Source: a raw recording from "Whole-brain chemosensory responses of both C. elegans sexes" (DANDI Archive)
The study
Adult hermaphrodites and males (NeuroPAL strain with GCaMP6s in all neuronal nuclei) are held in a U-shaped microfluidic trap, so head and tail share one field. Food, pheromone, odour, salt, osmotic and toxic cues flow past the nose in random order, each for 15 s followed by 45 s of buffer, to compare responses across the brain between the sexes.

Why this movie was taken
It is one recording of many, not chosen for what it shows, and may be uneventful. One adult male (20220329_m10) receives isoamyl alcohol 1:1,000,000 (weak odour) from 15.4 to 30.5 s, its first presentation in this recording; buffer flows before and after. Left panel: whole field, head on the right (nose up), tail on the left, mid-body out of view; green is GCaMP6s (brighter means more calcium), magenta a calcium-insensitive red nuclear marker. Small specks along the body can be gut autofluorescence. Right panel: the same head enlarged 2x, GCaMP6s alone in gray. Left-panel pixels are 0.4 µm. The clip has 160 volumes, about 0.38 s apart, 0 to 59.77 s. Each frame is a maximum projection of 23 smoothed planes, so nuclei at different depths can overlap. Contrast is fixed; motion and bleaching are uncorrected. Neurons are not labelled by name.

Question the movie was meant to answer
Does calcium in any head or tail neuronal nuclei change around odour delivery or removal, and if so, where and when?

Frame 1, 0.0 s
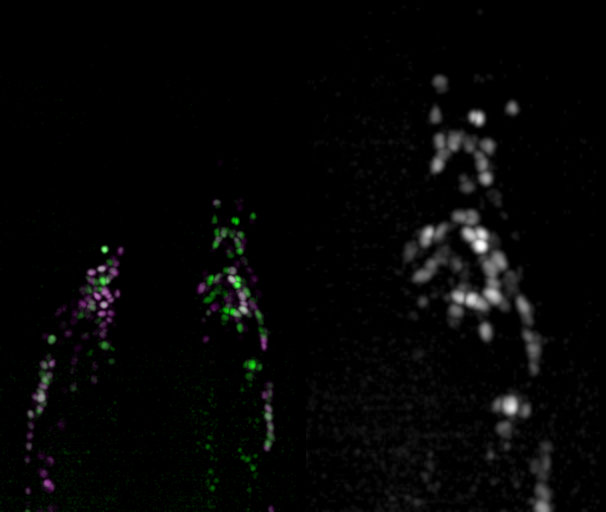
This adult male's nervous system is in buffer, about 15 s before its first isoamyl alcohol pulse. Sensory neurons extend dendrites to the nose. Their cell bodies lie in ganglia around the nerve ring, where they synapse with interneurons and motor neurons. Here only the nuclei are visible, and the dark gap between the anterior arch of nuclei and the dense group behind it probably holds the nerve ring's unlabelled processes. Behind the head, a file of nuclei carrying both markers follows one side, as expected of the retrovesicular ganglion and ventral cord. The crowded tail ganglia fit a male, whose tail contains many extra mating neurons.

In other work, isoamyl alcohol is sensed mainly by the AWC amphid pair, which is tonically active: odour lowers its calcium and removal produces a rebound. A response could therefore appear at onset, at offset, or downstream, and this weak dose may evoke little.

At this moment, GCaMP6s is bright in several nuclei of the main head ganglia and in one nucleus near the tail tip, and dim in others. One frame cannot separate high resting calcium from strong expression. The bright clump behind the head ganglia has little red marker, so it may be gut autofluorescence rather than neurons.

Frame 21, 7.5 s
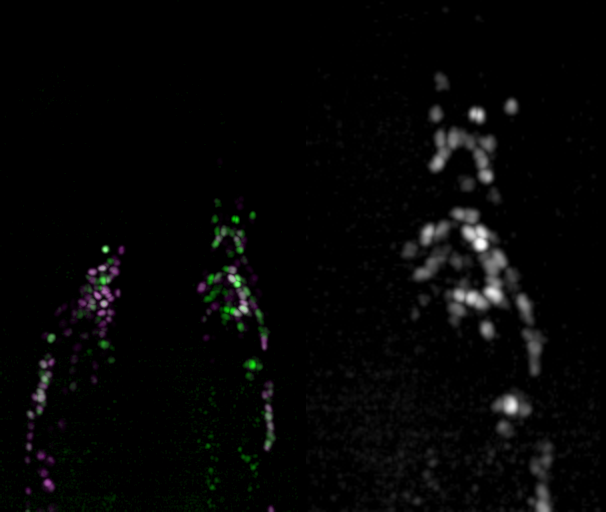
The male's nervous system stays close to a steady resting state in buffer, with no coordinated calcium change across the head or tail ganglia. The main head ganglia, the anterior nuclei and the tail-tip nucleus keep nearly the same GCaMP6s level over 7.5 s. Any tonic activity in them is therefore steady at this time scale, although stable brightness could equally reflect strong expression. The brightest head nucleus and the tail-tip nucleus already sit at the display ceiling, so in these two a fall would show but a rise would not.

The clear exceptions lie mainly in the calcium-insensitive marker. The foremost spot near the nose fades about fivefold in that marker within 7 s, smoothly and with a time constant near 2.5 s, while its GCaMP6s signal only halves. A spot beside the bright anterior pair flares in the red marker at about 2 to 3.5 s, another in the posterior body does so at about 5 s, and both then decay. Their neighbours do not move or change with them, so these are not calcium signals; a bleaching fluorescent inclusion is one possibility.

The clump behind the head ganglia is steady, which fits gut autofluorescence but does not exclude quiet neurons. Odour has not yet arrived, so none of this can be a response to it.

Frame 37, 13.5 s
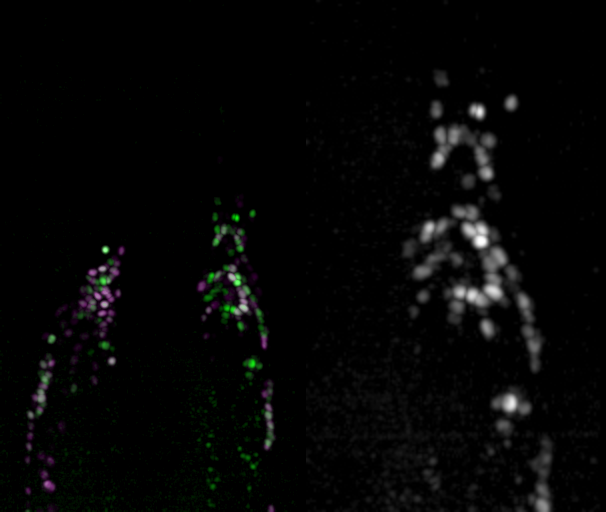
The male's nervous system is still in buffer, about 2 s before odour, and most head and tail nuclei hold the same GCaMP6s level. The bright nuclei of the main head ganglia, the anterior arch and the tail-tip nucleus extend the steady baseline.

One small nucleus at the rear edge of the head ganglia, on the side away from the ventral cord, nearly doubles in GCaMP6s between about 10 and 13.5 s. Its calcium-insensitive marker rises at least as much, so the nucleus is probably moving into the imaged depth rather than raising its calcium, while the head slides forward by about 0.6 µm. A few posterior-body nuclei fade in both markers at the same time. The worm therefore begins to shift in depth before odour arrives, and this shift could later imitate a response.

Near the rear of the tail ganglia, a single spot flares within about 1 s, between 11.7 and 12.8 s. It brightens roughly tenfold in the red marker and about threefold in GCaMP6s, then starts to fade, while its neighbours stay put. The stronger rise in the insensitive marker rules against calcium, and its isolation argues against tissue movement; its nature is unknown.

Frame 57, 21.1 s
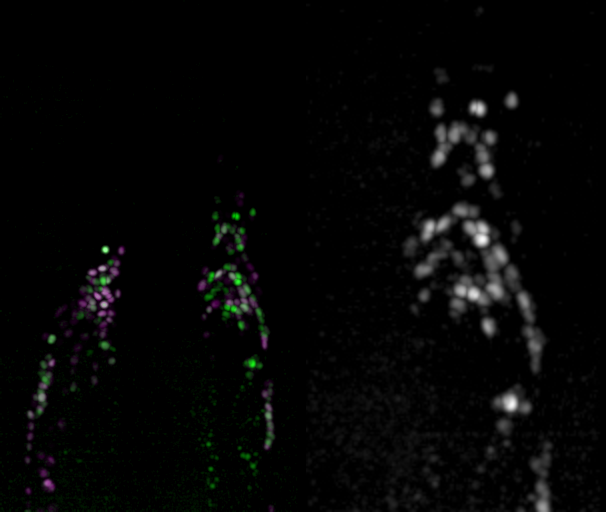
The male's nervous system enters the odour at 15.4 s without a clear calcium response in its first 6 s. What dominates the head instead is a shift in depth that began about 2 s before odour and is nearly complete by 21 s. Several large nuclei, including one beside the brightest nucleus and one at the ventral-cord end of the rear row, lose about 40% of their GCaMP6s signal. Their calcium-insensitive marker falls as much or more. Other nuclei at both edges of the ganglia gain in both markers.

That direction and timing would suit an odour-suppressed neuron such as AWC, but a calcium fall would not dim the red marker. Posterior-body nuclei change in step with the head, so the whole preparation is probably shifting in depth, and the forward slide is only 0.3 to 0.5 µm. The small rear-edge nucleus peaks at about 16 s and then falls back, in both markers, as if passing through the imaged depth.

Nuclei whose GCaMP6s is little affected by the shift, such as the bright pair in the middle of the rear row and the tail-tip nucleus, stay level. The rear tail spot decays smoothly toward its former level, unlike its steady neighbours. A small AWC decrease could still be hidden among overlapping nuclei; odour removal will be a further test.

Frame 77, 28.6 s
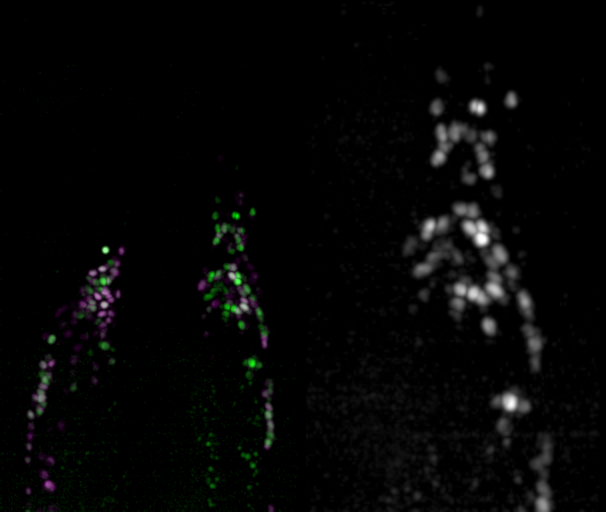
The male's nervous system remains in odour, about 2 s before removal, and still shows no coordinated calcium response. From about 24 s the depth shift reverses while odour is still flowing. The large nuclei beside the brightest nucleus and at the ventral-cord end of the rear row recover most of their GCaMP6s signal, and their red marker recovers with them. Nuclei at the opposite edges fade again in both markers. This recovery precedes removal, so it is not an off-response.

The small rear-edge nucleus, which had peaked near 16 s, fades to its pre-odour level by about 24 s. Its red marker follows the same course, so the change needs neither a spontaneous calcium rise nor suppression by odour.

One nucleus between the brightest nucleus and the rear row does not recover with the others. It keeps dimming, to a little over half its pre-odour level, but its red marker dims by the same fraction, so it is probably still leaving the imaged depth. The middle of the rear row and the tail-tip nucleus stay level. AWC suppression remains undetermined, and a rebound at removal is the next test.

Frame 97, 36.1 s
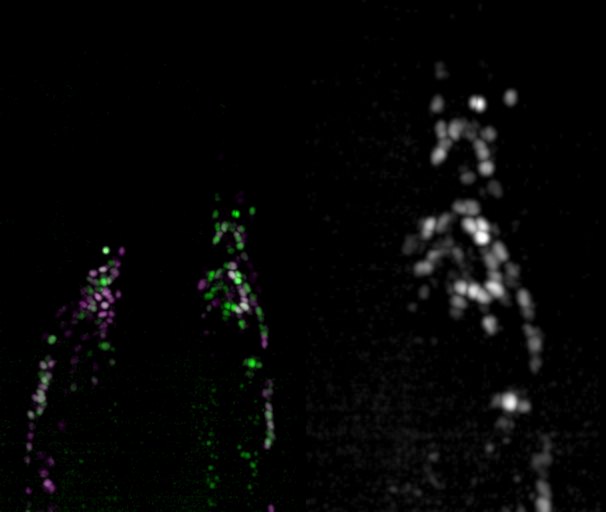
Odour leaves at 30.5 s, and in the first 5.6 s of buffer the male's nervous system shows no convincing off-response. The middle of the rear row and the tail-tip nucleus keep their GCaMP6s level, the anterior arch changes by only a few percent, and the remaining head nuclei complete the return from the depth shift that began during odour.

One nucleus on the ventral-cord side, between the brightest nucleus and the rear row, looks like an offset response. Its GCaMP6s rises from about half of its pre-odour level at 29 to 31 s to the full level by 35 s. The timing would suit an AWC rebound or a downstream neuron, but its calcium-insensitive marker makes the same excursion over the same seconds. The nucleus is therefore returning to the imaged depth after dimming during odour, and its calcium need not have changed.

A faint nucleus behind the arch also strengthens, again with its red marker, while the head slides forward by only 0.3 to 0.5 µm. In AWC, calcium starts to rise within about 1 s of odour removal and peaks within 10 s (PMC3426523), so a strong rebound should already be visible. A small one in a crowded nucleus could still be missed.

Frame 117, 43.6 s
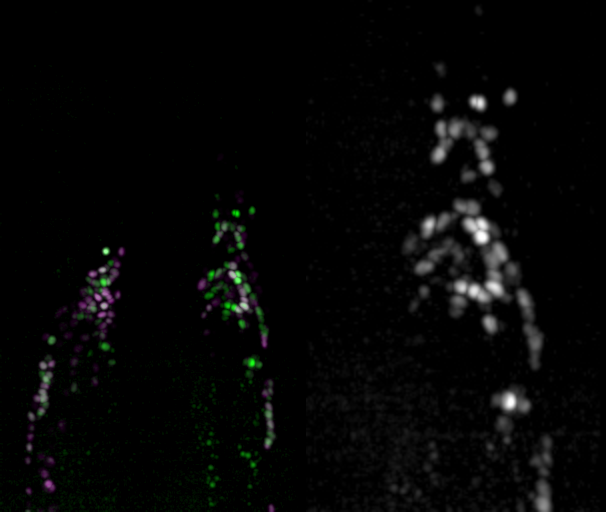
The male's nervous system stays quiet 6 to 13 s after odour removal, with no delayed response recruiting the head or tail ganglia. The brightest head nucleus, the anterior arch, the rear row and the tail-tip nucleus hold their GCaMP6s level. For most of this interval the head lies at nearly the same depth as before odour, sliding forward by less than 0.2 µm, so the comparison with baseline is a fair one.

The candidate offset nucleus between the brightest nucleus and the rear row stays close to its pre-odour level in both markers. In other work an AWC rebound peaks above baseline and then decays. A simple return to baseline, with the insensitive marker returning too, is better explained by recovery from the depth shift.

Toward the end, the small rear-edge nucleus on the side away from the ventral cord brightens again in both markers, just as it did before odour. This suggests that another shift in depth is starting.

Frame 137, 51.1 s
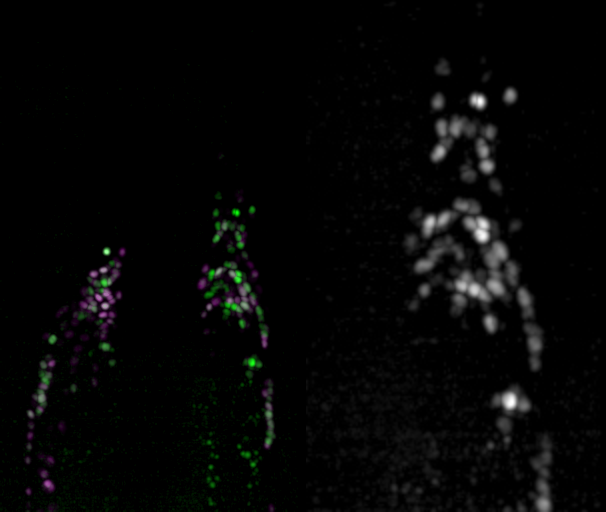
The male's nervous system stays quiet 13 to 21 s after odour removal, while the head repeats the depth shift it made around odour onset, now in plain buffer. The nucleus at the ventral-cord end of the rear row dims by nearly a third, mostly between about 46 and 51 s, and so does one beside the brightest nucleus; their red marker falls with them. Over the same seconds, faint nuclei emerge in both markers at the edges of the main head ganglia, and posterior-body nuclei change in step. The head slides forward by only about 0.3 µm.

The same nuclei dimmed and emerged at 15 to 21 s. Because the pattern recurs without odour, odour is not needed to produce it. The small rear-edge nucleus again peaks as the shift passes its depth, near 49 s, in both markers.

The candidate offset nucleus just ahead of the rear row stays at its pre-odour level in both markers about 20 s after removal. The tail-tip nucleus and the middle of the rear row are also level, so no late calcium response is evident.

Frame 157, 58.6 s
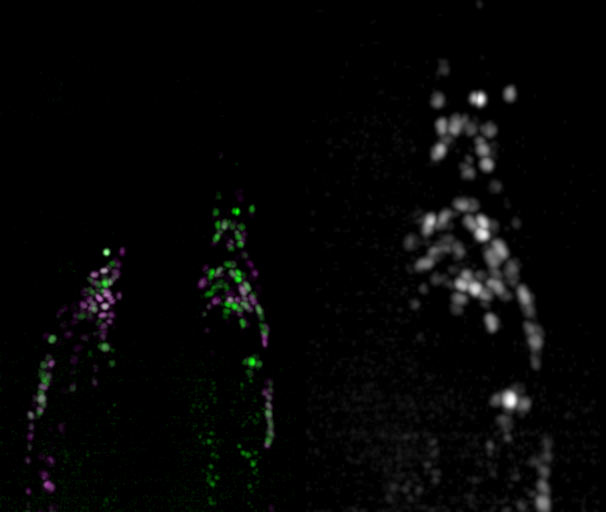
The male's nervous system ends the recording in buffer, 28 s after odour removal, still without a coordinated calcium change in head or tail. The anterior arch and the tail-tip nucleus hold their GCaMP6s level. The brightest head nucleus and its neighbours dim slightly as their red marker falls, while the depth shift settles.

The small nucleus at the rear edge of the head ganglia, on the side away from the ventral cord, dims mostly between about 51 and 56 s, and its red marker follows. It occupies the same place as the nucleus that rose before odour. Both of its rises and falls match the depth shift rather than the stimulus. The anterior nuclei advance by about 0.4 µm and the main ganglia by about 0.25 µm.

The head now lies at nearly the same depth as at 20 to 25 s, in odour, and this allows a direct comparison. Most measurable head nuclei are within about 15% of their level in odour. The largest difference, in the nucleus just ahead of the rear row, is matched by its red marker.

Overall, this first weak pulse evokes no convincing response at onset or offset. A small AWC response could still be hidden by overlap and movement, so this does not show that the male failed to sense it.

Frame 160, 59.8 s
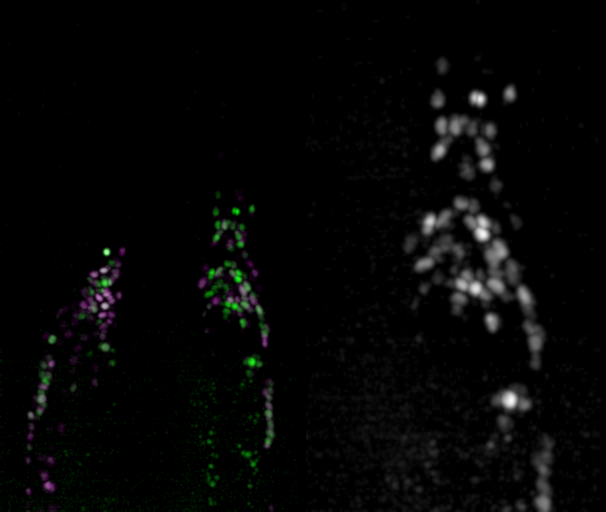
The male's nervous system does not visibly change state in the last 1.2 s of buffer, 28 to 29 s after odour removal. The brightest head nucleus, the anterior arch, the ventral-cord file and the tail-tip nucleus all keep their GCaMP6s level. The clump behind the head is steady too, as expected if it is gut autofluorescence.

The faintest nuclei at the rear edge of the head ganglia, on the side away from the ventral cord, and one at the ventral-cord end of the rear row flicker slightly. These changes are no larger than the volume-to-volume noise of the preceding seconds, and the depth of the head is steady, so they need no biological cause. GCaMP6s in nuclei also reports calcium slowly, so an interval this short could reveal only a strong change. The conclusion therefore stands: no convincing response to this weak pulse, with a small AWC signal not excluded.

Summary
In *C. elegans*, amphid sensory neurons detect odour at the nose and signal to interneurons and motor neurons in the nerve ring. In other work, isoamyl alcohol suppresses AWC and its removal produces a rebound (PMC3426523, PMC8600271); weak doses can also activate AWA and AWB (PMC8600271). Here nuclear GCaMP6s reports calcium in unnamed neurons.

Before odour (0 to 15.4 s), most of this male's head and tail nuclei stayed steady. From about 13 s the preparation shifted in depth. Several large head nuclei dimmed by about 40% and others emerged, in GCaMP6s and in the calcium-insensitive marker alike. The shift peaked near 23 s, reversed from 24 s while odour still flowed, and had ended by about 34 s. It recurred in plain buffer from about 45 s and persisted to the end. One nucleus between the brightest head nucleus and the rear row dimmed to half during odour and recovered from 31 to 35 s, with its red marker following. The middle of the rear row and the tail-tip nucleus stayed level, and the anterior arch changed only slightly.

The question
The movie answers this only partly. It shows no coordinated calcium change in the head or tail ganglia at delivery or removal. The apparent onset and offset changes are matched by the red marker, start before odour or reverse before its removal in most nuclei, and recur without odour. At matched depth, most measurable head nuclei have similar GCaMP6s in odour (20 to 25 s) and in late buffer (52 to 59 s). After allowing for the red marker and the shift, no clear onset or offset step remains, and a 25% step in a well-separated nucleus should have been detectable. Another male given only buffer also shows strong changes in both markers around the flow switch, so such changes do not require odour. Smaller responses, or ones in overlapping nuclei, remain possible. The brightest head nucleus and the tail-tip nucleus sit at the display ceiling, so rises there could not be seen. One trial cannot show whether the male sensed this dose.

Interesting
1. Head and posterior body shift in depth together, twice, about 32 s apart. The first shift overlaps the odour and could be mistaken for an on and off response. Body movement, flow pressure or stage drift could cause it. I am confident of the shift, not the cause. Three-dimensional tracking and repeated buffer-only switches would test it.

2. The head lengthens unevenly. From 0 to 59.8 s, nuclei near the nose advance about 3.5 µm, the main ganglia about 2.3 µm and the clump behind them about 1.2 µm, while the tail tip retreats about 1 µm toward the mid-body. The male may be sliding headward or relaxing its body-wall muscle. I am confident of the displacement, not the cause. Muscle GCaMP or paralysed males would help.

3. Isolated spots flare in the red marker and then fade: beside the anterior pair at about 2 to 3.5 s, in the posterior body at about 5 s, and in the tail at about 12 s. The tail spot rises roughly tenfold within about 1 s and then decays over several seconds without moving; the foremost nose spot is already fading at 0 s. They are not calcium. The green flash of gut granules reported in *C. elegans* larvae is not seen in adults or as a rise in red (PMC12610399), so the source is unknown. Spectral imaging and a strain without the red marker would help.

